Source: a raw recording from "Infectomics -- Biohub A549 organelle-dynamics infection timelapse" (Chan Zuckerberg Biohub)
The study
Live A549 human lung adenocarcinoma cells carrying fluorescent reporters are imaged in 3D over time on Mantis, a correlative label-free and light-sheet microscope. With this marker the archive holds 45 dengue fields (MOI 5, five wells) and 9 uninfected fields (one well), collected to follow organelle and reporter dynamics during infection.

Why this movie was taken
It is one dengue field, from well B3, not chosen for what it shows. Left: fluorescence; green = G3BP1, a cytosolic protein that gathers in stress granules; magenta = pAL40, a viral infection reporter. From general knowledge, not the record, such sensors are anchored in the endoplasmic reticulum and move into the nucleus once cut by the viral protease. Right: label-free phase, same field, one plane. 67 frames, 30 min apart, 5 to 38 h after infection (taking the archive's 'hours post perturbation' as the first frame); 0.227 µm per pixel. Frame 42 appears to be the one empty in the archive, shown black. Fluorescence is a projection that may miss part of the cells' depth, shown at gamma 0.7 with fixed contrast; bright parts can saturate. Bleaching, drift and focus are uncorrected.

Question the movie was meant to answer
Do the distributions of G3BP1 and the infection reporter, and the cells' shape, change over the recording, and if so when and in which cells?

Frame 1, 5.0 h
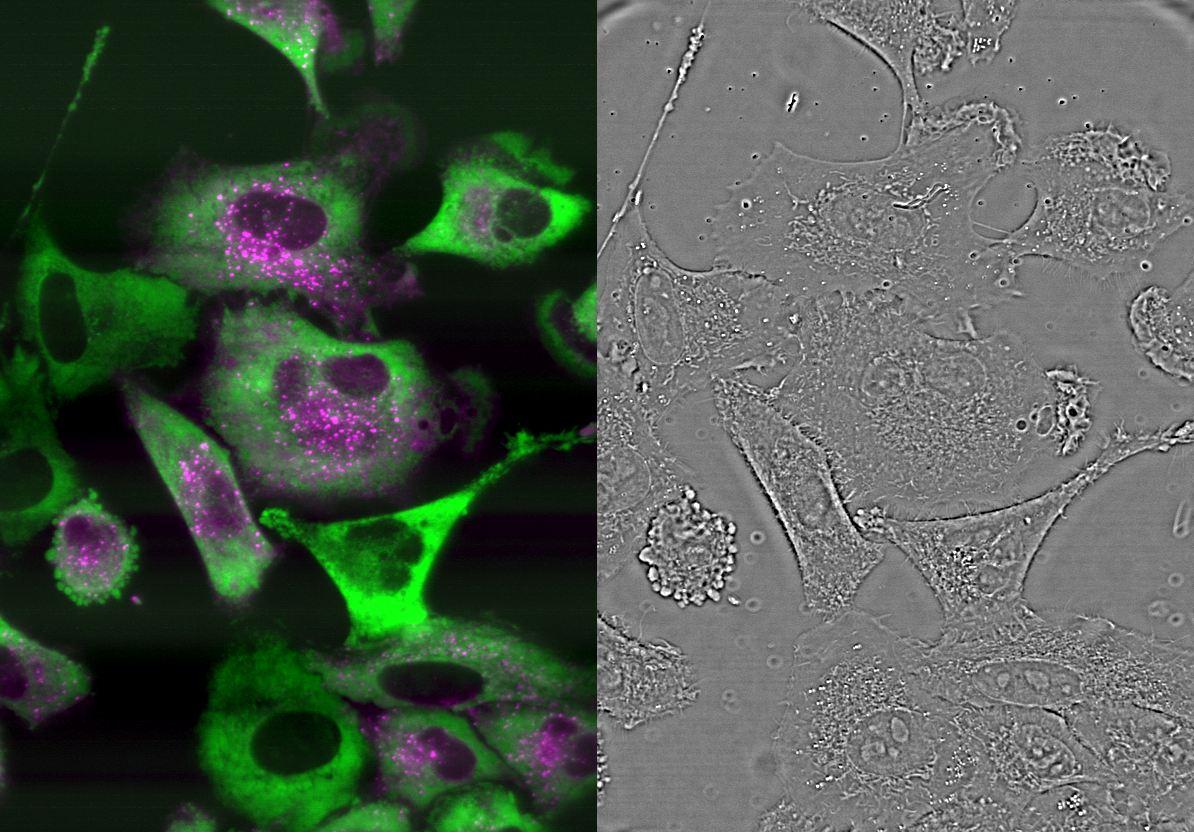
These A549 lung cells are at an early point in dengue infection, and the reporters show no clear stress or viral protease response yet. Dengue enters by endocytosis and has its RNA translated at the endoplasmic reticulum (ER), where the viral protease cuts the new polyprotein. If pAL40 works like typical sensors of this kind, the same protease frees it from the ER to enter the nucleus. G3BP1 reads the host side: when translation initiation stalls, for instance after PKR senses double-stranded RNA, it condenses with idle mRNAs into stress granules. In other work, dengue often blunts that response, so granules need not appear.

Now G3BP1 fills the cytoplasm smoothly and is excluded from nuclei, with no distinct granules, as expected of cells still translating. Its level differs widely between cells. pAL40 is strong in some cells and almost absent in others, so not every cell can report. It sits mainly in puncta beside the nucleus, probably reporter clustered in ER or lysosomes; nuclei hold only a faint haze, which in a projection could come from above or below.

Most cells are spread and attached, including one that appears binucleate. One is rounded and covered in blebs, from death, division or poor attachment; a single frame cannot say which.

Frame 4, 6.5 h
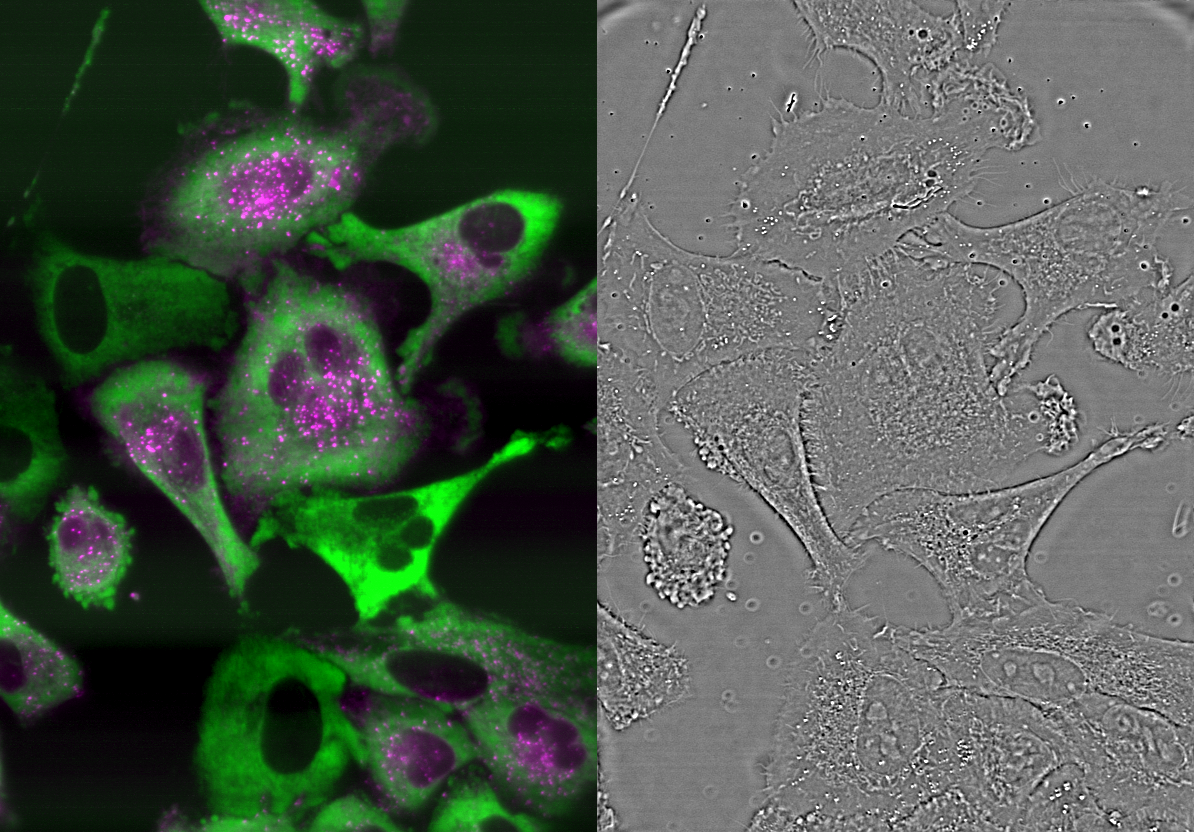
The cells are still behaving like healthy, migrating A549 cells, with neither a stress-granule response nor clear protease reporting. The upper-right cell that was compact at 5.5 h has stretched out and extended two protrusions, one reaching its neighbour. The spindle-shaped cell has broadened at one end into a ruffled front and drawn its other end into a thin tail, probably through actin-driven advance and myosin-driven rear contraction. This is ordinary motility and need not reflect infection.

G3BP1 stays smooth throughout, so no granules have formed despite this remodelling. pAL40 puncta rearrange between frames but remain discrete. In the upper, spread cell they now lie over the nucleus, but as separate spots rather than a filling haze, so they are probably vesicles above or below it, not released reporter. That mobility favours endosomes or lysosomes over fixed ER clusters.

The blebbed cell has stayed rounded for 1.5 h with its G3BP1-excluding nucleus apparently intact, which makes division unlikely.

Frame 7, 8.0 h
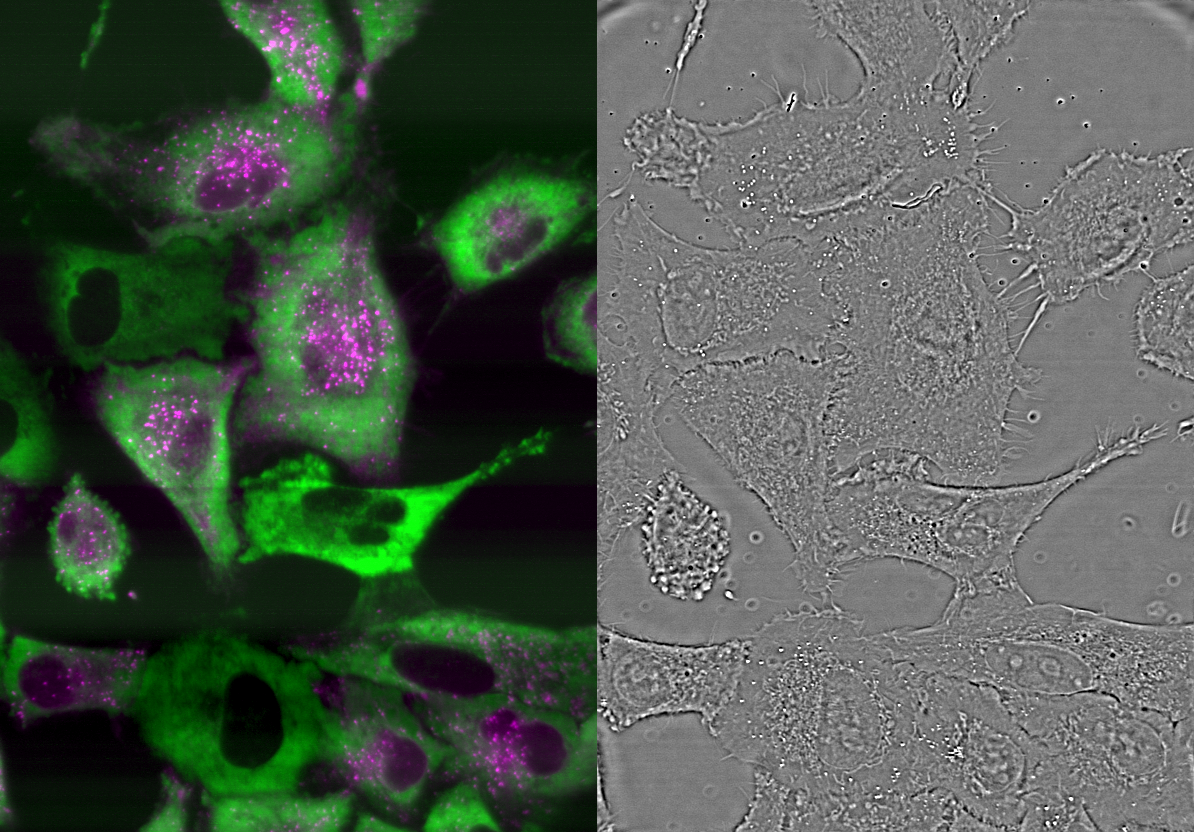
The cells are still remodelling through ordinary motility, with no visible shift in either reporter. The upper-right cell has withdrawn the arm that reached toward its neighbours and pulled in its rear, first narrowing and then compacting by 8.0 h, with thin retraction fibres left attached to the substrate. Actomyosin contraction outpacing adhesion would do this. The large central cell has extended into the gap, while the upper spread cell has swapped its protrusion from one side to the other, probably by relocating actin assembly.

G3BP1 remains smooth in the cell bodies. Its bright patches in the bright cell's front and thin tail match ruffles and swellings in phase, so they reflect local thickness rather than stress granules. pAL40 is still punctate; the central cell's spots now overlie its nuclei, which overlap in projection, and no nucleus has clearly filled with reporter.

The blebbed cell persists without spreading, dividing or breaking up, so it is poorly attached or dying slowly.

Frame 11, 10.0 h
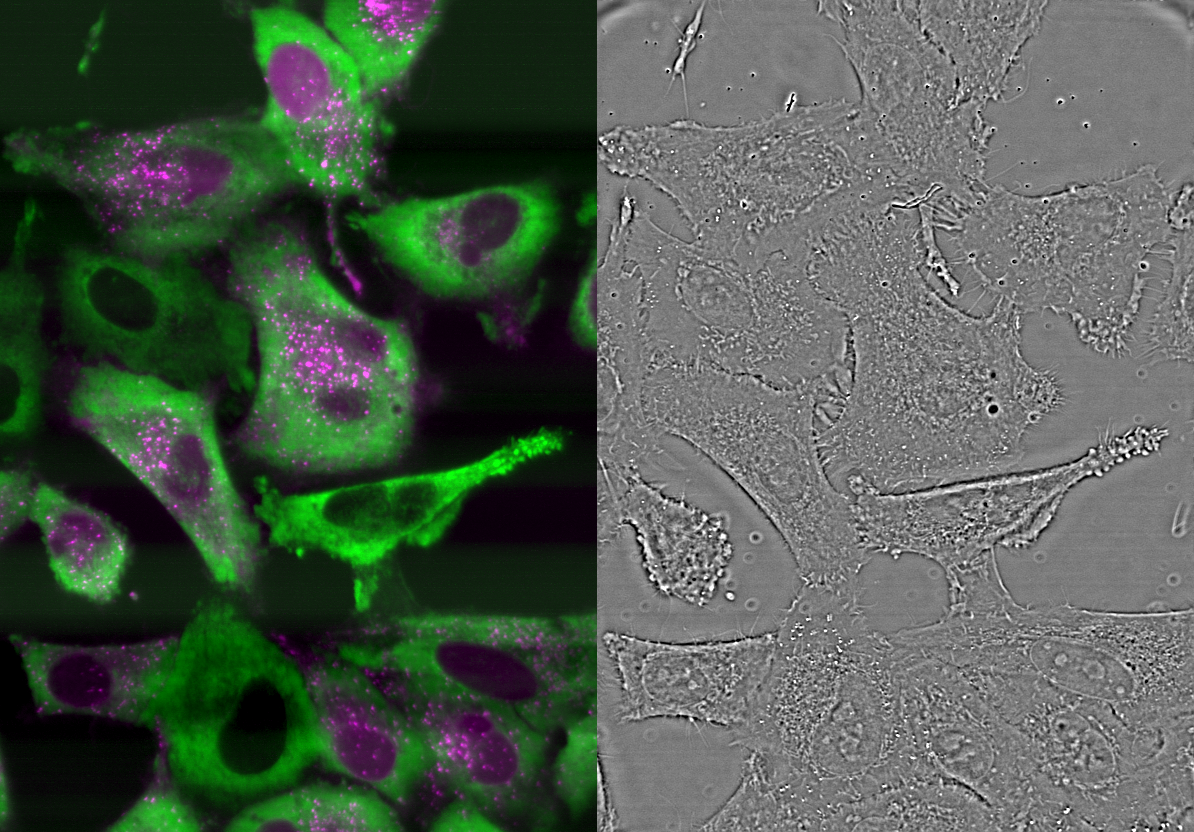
The cells keep migrating without a stress-granule response, but one nucleus now carries a clear, diffuse pAL40 signal. It belongs to a cell that crawled in from the top edge and was cut off by the frame before about 9.0 h, so its onset is unknown. Early protease cleavage is the likelier explanation: nuclei in uninfected fields of this dataset stay dim, and a similar ER-anchored dengue reporter starts to enter nuclei about 8 h after infection [PMC9640912]. A high baseline of unanchored reporter in this one cell is not excluded, especially as its cytoplasmic puncta remain.

In the large central cell, the overlapping nuclei have separated and the puncta have gathered beside and between them, probably as endosomes or lysosomes drawn along microtubules toward the centrosome. The upper-right cell spread a broad lamella toward this neighbour by 8.5 h, then narrowed it to a point by 10.0 h. The bright-G3BP1 cell has narrowed too; its G3BP1 is brightest in ruffles and knobby protrusions, not in discrete cytoplasmic granules.

The blebbed cell has elongated and extended toward a neighbour since 9.0 h, so my earlier suggestion of slow death now looks less likely than weak attachment.

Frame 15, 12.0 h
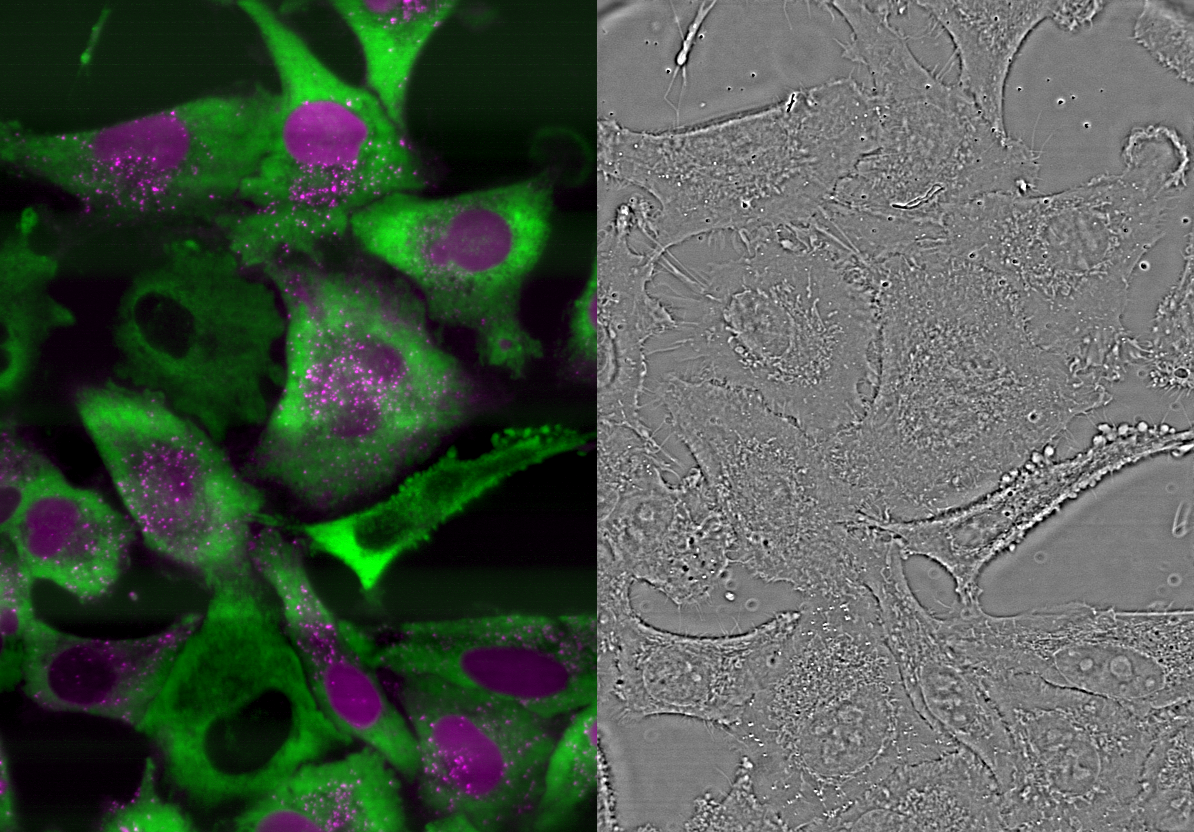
Several cells now appear to be moving pAL40 into their nuclei, the first change that looks like a viral protease response. The nucleus noted at 10.0 h has brightened further, and diffuse signal has risen steadily in the upper spread cell, the upper-right cell and several cells below. The large central cell's two nuclei stay dim despite abundant puncta, and cells with little reporter keep dark nuclei, so a general rise in background is unlikely. Protease cutting reporter from the ER would fit, with timing set by each cell's infection. Slow leakage of unanchored reporter fits less well, because nuclei in uninfected fields of this dataset stay dim over the same hours while two other infected wells show the same rise. Persisting puncta show that not all reporter is redistributed.

G3BP1 stays smooth, so these cells show no granule response. Motility continues: the upper-right cell reached toward its neighbours, then withdrew by 12.0 h. The bright-G3BP1 cell narrowed, with blebs along one edge, probably cortical contraction. The formerly blebbed cell has flattened, supporting weak attachment over death.

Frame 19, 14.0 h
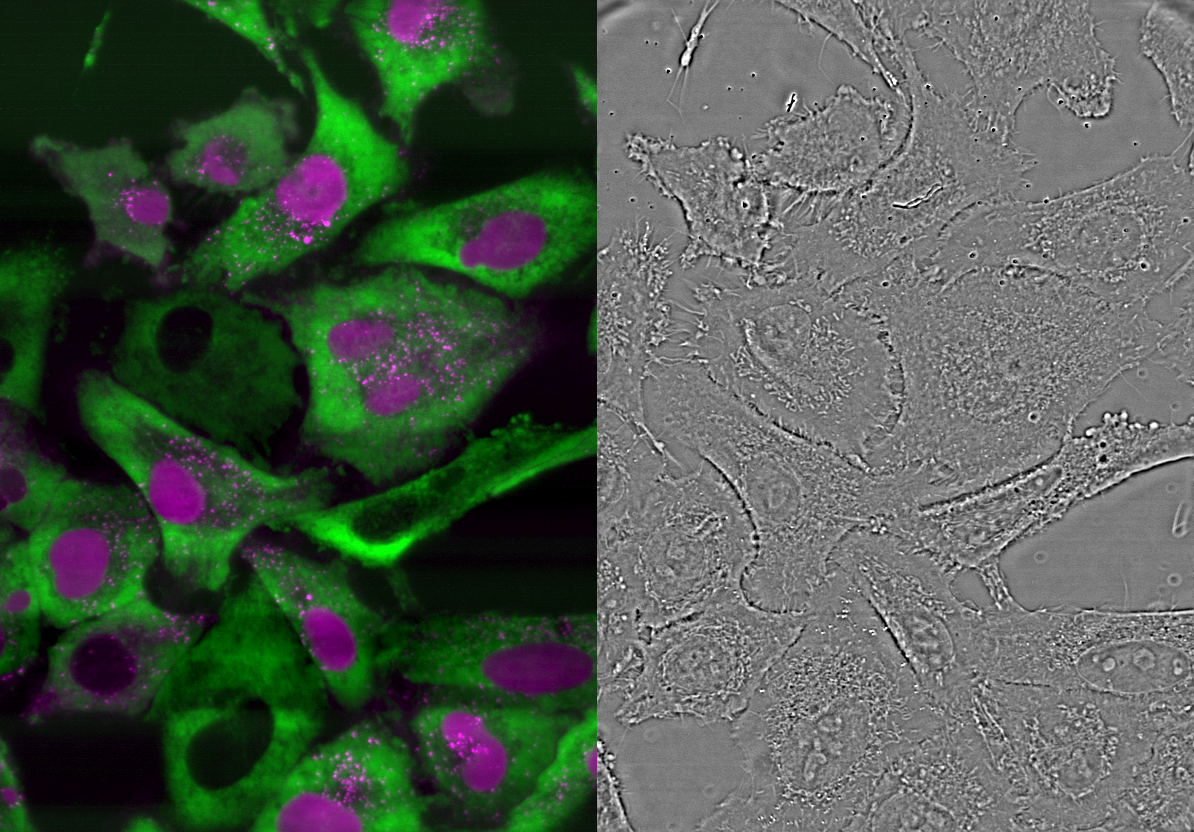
The upper spread cell has divided, so at this stage the cell cycle is still running in at least one cell with nuclear reporter. The cell was compact at 13.0 h; by 13.5 h it had rounded up, leaving radiating retraction fibres, and its diffuse pAL40 had spread through the cell, probably because the nuclear envelope had broken down. By 14.0 h two daughters are spreading, each with pAL40 concentrated again in a small nucleus, so this pool is probably soluble and re-imported. Its puncta never dispersed, which suggests a separate, membrane-bound pool. The daughters' dim G3BP1 may reflect tall cells partly missed by the projection.

Nuclear pAL40 has also risen in the large central cell's two nuclei, dim at 12.0 h, and in the elongated cell below, neither of which divided. Mitotic mixing therefore cannot explain these rises; delayed protease cleavage could. One lower-left nucleus stays dim despite cytoplasmic reporter, so timing differs between cells. G3BP1 still forms no granules.

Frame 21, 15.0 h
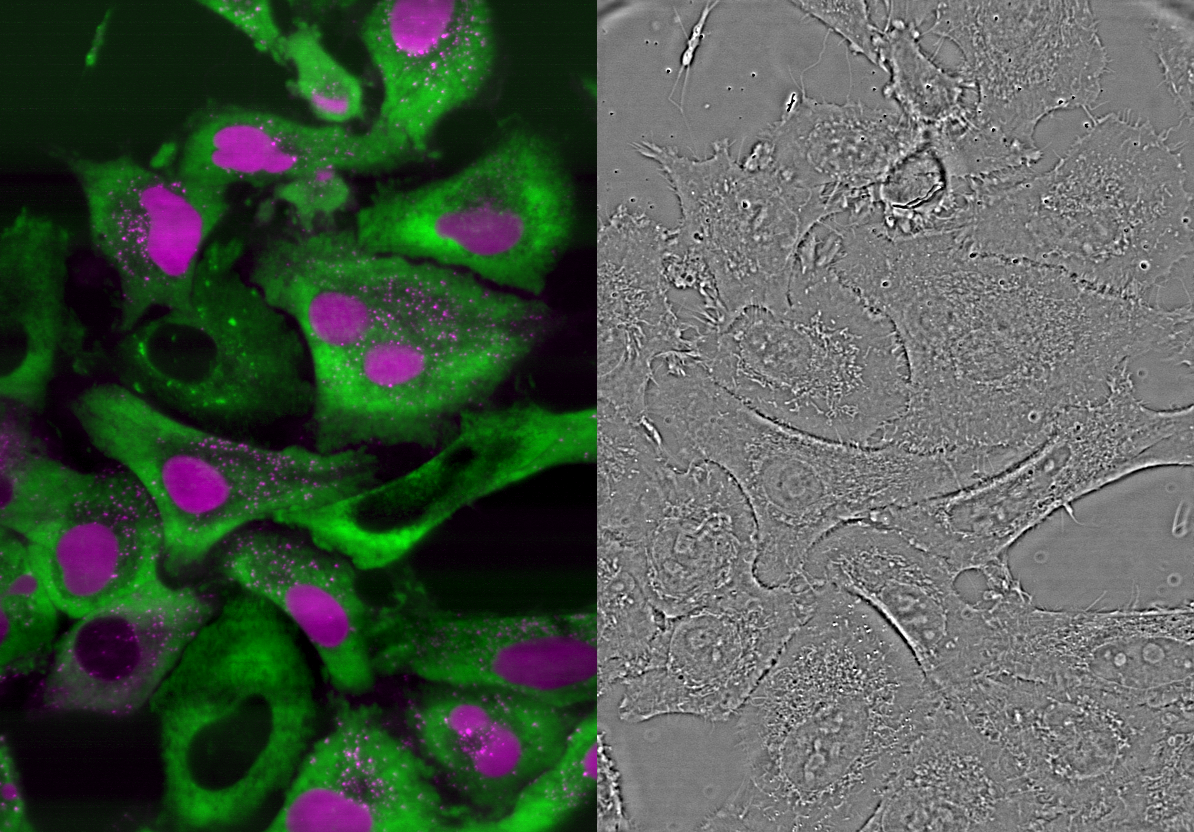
One cell has formed the first discrete G3BP1 granules, probably stress granules. It is the low-G3BP1 cell beside the large central cell: its cytoplasm was smooth at 14.5 h, and by 15.0 h bright foci of varied size are scattered through it, so assembly took under 30 min. That speed suits G3BP1 condensing with untranslated mRNA after initiation stalls. The cell stays spread and its neighbours remain smooth, so a shared stress is unlikely. PKR sensing viral RNA could be the trigger, but with almost no pAL40 this cell cannot report its infection.

Another cell with nuclear reporter has divided: the cell below the top edge rounded up by 14.5 h and became two compact bodies by 15.0 h, so cycling continues. The earlier daughters have flattened, their nuclei refilled with pAL40 and their G3BP1 brighter, supporting my view that the projection had missed part of them. Nuclear pAL40 also rises further in the large central cell, without granules there.

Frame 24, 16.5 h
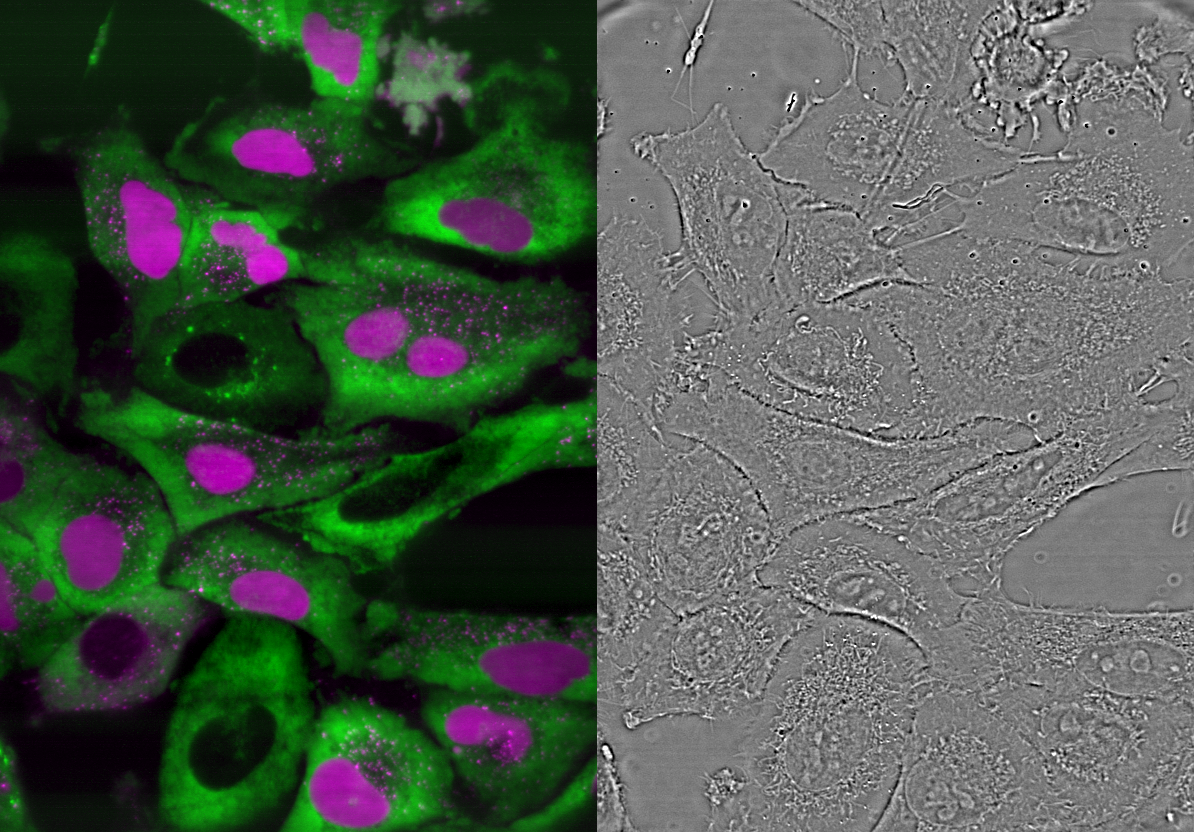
The G3BP1 granules have persisted for at least 1.5 h in the same cell while moving inward. Scattered foci at 15.0 h have gathered around the nucleus by 16.5 h, many of them small, while the cell rounded its outline but stayed spread. Stress granules are known to travel along microtubules and to fuse and split, so this is probably redistribution, with translation still arrested. Strong pAL40 neighbours remain granule-free, so nuclear reporter does not predict the response here.

The two bodies seen at 15.0 h have respread as daughters, with pAL40 back in bright nuclei by 16.0 h, again suggesting import of a soluble pool. The lower daughter's nucleus changes between lobed and elongated.

A third nuclear-reporter cell, at the top, rounded up on retraction fibres at 16.0 h with pAL40 mixed through it, consistent with mitosis. By 16.5 h it blebs heavily; cytokinesis or death could cause that. The dim lower-left nucleus remains unchanged.

